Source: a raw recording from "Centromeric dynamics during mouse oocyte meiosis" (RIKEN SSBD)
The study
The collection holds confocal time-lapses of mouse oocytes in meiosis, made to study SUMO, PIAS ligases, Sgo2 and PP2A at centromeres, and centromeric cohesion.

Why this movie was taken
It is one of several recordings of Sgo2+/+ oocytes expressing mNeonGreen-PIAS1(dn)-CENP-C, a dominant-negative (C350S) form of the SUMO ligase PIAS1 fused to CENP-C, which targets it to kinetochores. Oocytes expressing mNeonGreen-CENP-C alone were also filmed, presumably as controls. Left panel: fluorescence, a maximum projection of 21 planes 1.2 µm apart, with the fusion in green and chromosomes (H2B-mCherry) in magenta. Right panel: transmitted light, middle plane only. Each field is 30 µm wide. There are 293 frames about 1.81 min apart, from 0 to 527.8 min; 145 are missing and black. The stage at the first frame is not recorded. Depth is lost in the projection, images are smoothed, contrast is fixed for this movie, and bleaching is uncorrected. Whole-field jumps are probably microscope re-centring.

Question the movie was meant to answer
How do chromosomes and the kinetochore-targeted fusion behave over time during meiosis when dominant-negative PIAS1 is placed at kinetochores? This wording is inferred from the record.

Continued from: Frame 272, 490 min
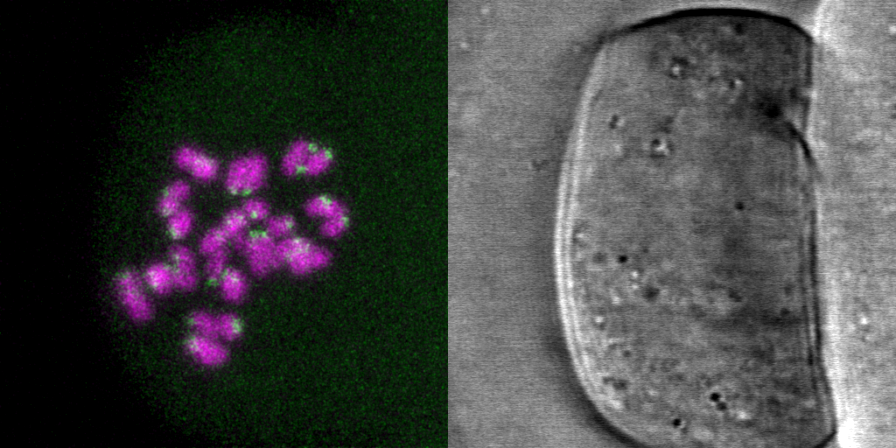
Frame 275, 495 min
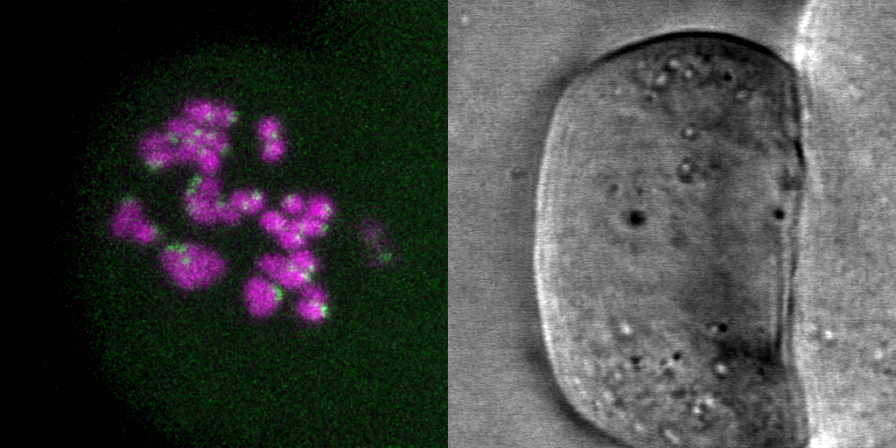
The chromosome set, probably in the polar body, breaks up again within about five minutes, so its attachments remain too weak or unbalanced to hold a common centre. At 492 min several chromosomes run as short branches into a central cluster with fusion foci inside it, resembling a transient aster. By 495 min that centre is gone, leaving an upper clump, a curved chain and two smaller groups, with no preceding plate or opposed sets. Several bodies nearest the neighbouring cell carry foci on the side facing it, so local pulling that way is possible; others show no shared orientation.

The membrane fold persists at 492 min and has largely relaxed by 495 min, so cortical movement may have stirred the chromosomes.

At 495 min one two-lobed body has a focus at its junction, fitting joined sisters. A faint body with foci appears just beyond the mid-plane boundary; it may be an outlier or belong to the neighbour, as its depth is unknown.

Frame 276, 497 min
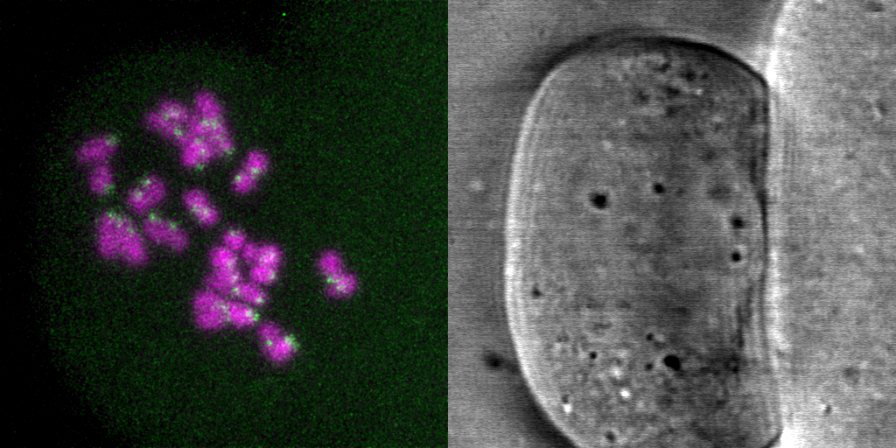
The chromosomes, probably in the polar body, are being stirred together more than pulled apart. Matching them tentatively between frames and allowing for the field shift, left-hand members move toward the upper clump, that clump moves toward the neighbouring cell, right-hand members move downward, and the lowest ones sweep back. This shared turn of roughly 1–4 µm in under two minutes, inside an outline that barely changes, fits cytoplasmic swirling carrying loosely anchored chromosomes. It weakens the local pull toward the neighbour I suggested at 495 min, although motion in depth may contribute.

The curved chain has come apart into three short bodies, with no plate or opposed sets. Several separate bodies carry paired foci at mid-length or along one side, fitting dyads with joined sister centromeres; a bent pair further out could be two touching chromatids.

The faint outlier is now bright and two-lobed, with foci at its junction, probably because it entered the imaged depth. It seems to turn with the set, but still overlaps the boundary, so its cell is uncertain.

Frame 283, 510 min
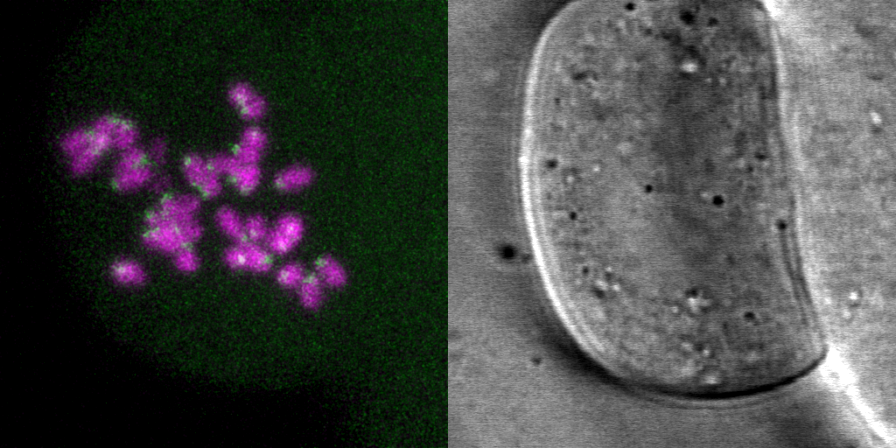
The chromosomes, probably still in the polar body, keep moving and briefly meeting without being organised around a stable pole. The shared turn weakens by 499 min and is no longer coherent by 501 min, when several left-hand bodies lie in an arc along the far side. By 506 min many touch in a branched array, and by 510 min this has parted into several clumps and single bodies, still spread over about 21 µm; left-hand bodies move up and upper ones toward the neighbour, so a turn in the earlier direction has probably resumed. The membrane stays largely unfolded and granules are redistributed, favouring unsteady cytoplasmic flow over cortical contraction. In the largest clump at 510 min many fusion foci sit along the edge, unlike an aster that draws kinetochores inward.

The outlying group projects up to about 4 µm past the mid-plane boundary at 501 min, but by 510 min its probable members lie at or just inside it. They therefore probably belong to this cell, beneath or above a sloping boundary.

Two bent bodies at 501 min carry foci near their bends, fitting dyads with splayed arms and joined centromeres. Crowding still leaves partial cohesion loss unresolved.

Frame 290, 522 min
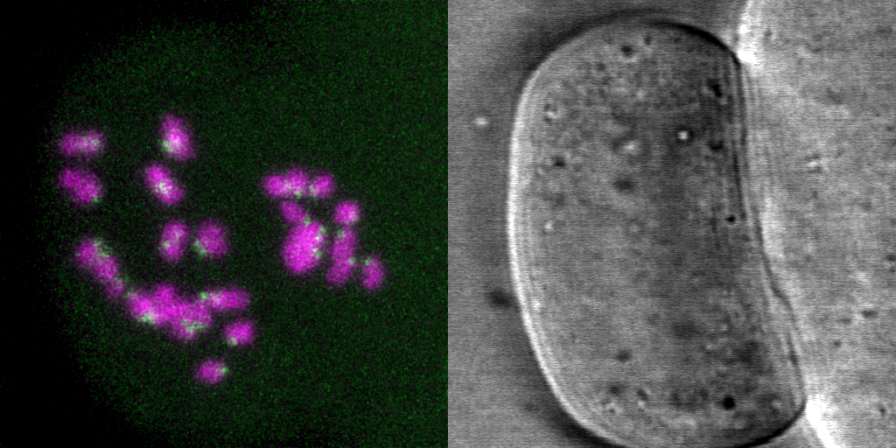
The chromosomes, probably still in the polar body, are again being carried round by cytoplasmic flow, but the circulation seems to have reversed. Allowing for the field shift, bodies near the neighbouring cell move up, by about 6 µm between 512 and 517 min, upper ones move left, left-hand ones drift down and the lowest sweep right. The outline does not rotate with them. Such a reversal is easier to explain by changing flow than by a fixed spindle. A shallow fold beside the neighbour at 512–517 min largely relaxes by 522 min, so cortical contraction may contribute.

The left clumps merge, then draw into a curved chain, while another cluster gathers near the neighbour. This is not anaphase II: no plate preceded it, and fusion foci do not consistently lead.

Two touching bodies part by 522 min. Each carries clustered foci, so they are probably separate dyads, not separating sisters. I resolve about 20–22 bodies, but with so much overlap this count neither supports nor excludes partial cohesion loss.

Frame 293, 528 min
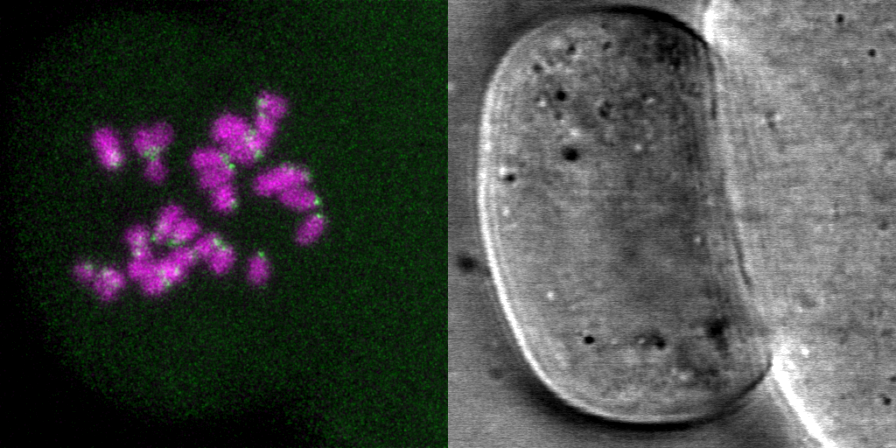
The chromosomes, probably still in the polar body, draw closer together in the last minutes while being carried round, without reaching bi-orientation. The array narrows from about 22 to 17 µm. Allowing for the field shift, bodies near the neighbouring cell keep moving up, the lowest sweep right and the left-hand ones move inward. With a smooth boundary and rearranged granules, this fits continuing flow; weak microtubule pulling may add to the gathering, but kinetochores share no common direction.

One V-shaped body with foci at its junction could be a splayed dyad, although a third body touches it there. Two others have centromeric ends facing across about 1 µm, which could be stretched sisters or merely neighbours. Cohesion loss therefore stays unproven.

The recording ends with condensed chromatin and fusion still on centromeres, with no metaphase II plate or ordered anaphase II seen. Without the oocyte's own set or a control here, this disorder cannot be attributed to the PIAS1 mutant.

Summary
Meiosis I separates homologues when separase cuts arm cohesin; Sgo2-PP2A normally protects centromeric cohesin, keeping sisters joined. At 0 min the oocyte holds compact, separate chromosomes, probably bivalents near the end of prometaphase or at metaphase I, with the fusion in kinetochore foci. Homologues separate between 63 and 69 min. By 78 to 81 min they form two mirror-image groups at least 20 µm apart, with a furrow already between them. The set that stays in view gathers under the cortex of a large lobe, becoming a ring by 136 min. It remains condensed without visible nuclear re-formation, then loosens into two joined rosettes (166 min), a ragged line (192 min) and individual bodies (213 min). Opposed cortical folds come and go at 244 to 257 min. The chromosomes then cycle to 528 min between gathering (for example 260, 287, 360, 412 and 486 min) and dispersal (282, 327, 378, 421 and 479 min), with no metaphase II plate or ordered anaphase II. The lobe shows a closed outline at 275 to 282 min beside a larger neighbour, so it is probably the first polar body. Weak microtubule pulling and cytoplasmic flow probably both move its chromosomes.

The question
The movie answers this partly. The fusion stays in centromeric foci from 0 to 528 min, and its presence does not prevent homologue separation here. Afterwards the followed set disperses and cycles without bi-orienting. Partial loss of sister cohesion is likely but not proven: at 240, 313 and 318 min four or five isolated rods at a time carry one resolved focus and hold about one-fortieth of the set's H2B signal, as single chromatids would, while two-lobed or splayed bodies with foci at their junctions suggest that some dyads survive. This movie alone cannot show that mutant PIAS1 is the cause, because the set is probably in the polar body and the oocyte's own set is mostly out of view. In the sampled frames of two sibling recordings of the same fusion, the set left in the oocyte also scatters, with many single rods and no lasting compact plate, which makes an effect of the fusion more plausible. A third sibling stays in meiosis I throughout. The long CENP-C control keeps its bivalents in a compact array and is in anaphase I only at its end, about 437 min, so it gives no later comparison.

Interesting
1. The probable polar body looks large, up to about 20 by 28 µm in the imaged plane. In other mouse oocytes polar bodies enlarge when the spindle fails to migrate and push out the cortex after anaphase onset, sometimes even with the spindle near the cortex (PMC6168559). The size is clear in this plane, the cause a guess. Labelling spindle and membrane, and measuring volumes in controls, would test it.

2. Chromosomes turn together by roughly 10° in under two minutes inside a nearly unchanged outline at 495–497 min, and the direction is reversed by 512–522 min. Actomyosin-driven flow could be carrying weakly anchored chromosomes. I am moderately confident of shared movement, less of its driver. Tracking cytoplasmic particles and chromosomes in 3D, with acute actin or microtubule disruption, would separate flow from pulling.

3. The chromatin stays condensed for more than seven hours after anaphase I, while centromeres briefly converge at 260 and 318 min. Polar-body cytoplasm may retain M-phase kinase activity and some microtubule-organising capacity. Condensation is clear; the asters are tentative. A CDK1 activity reporter and labelled tubulin would test both.

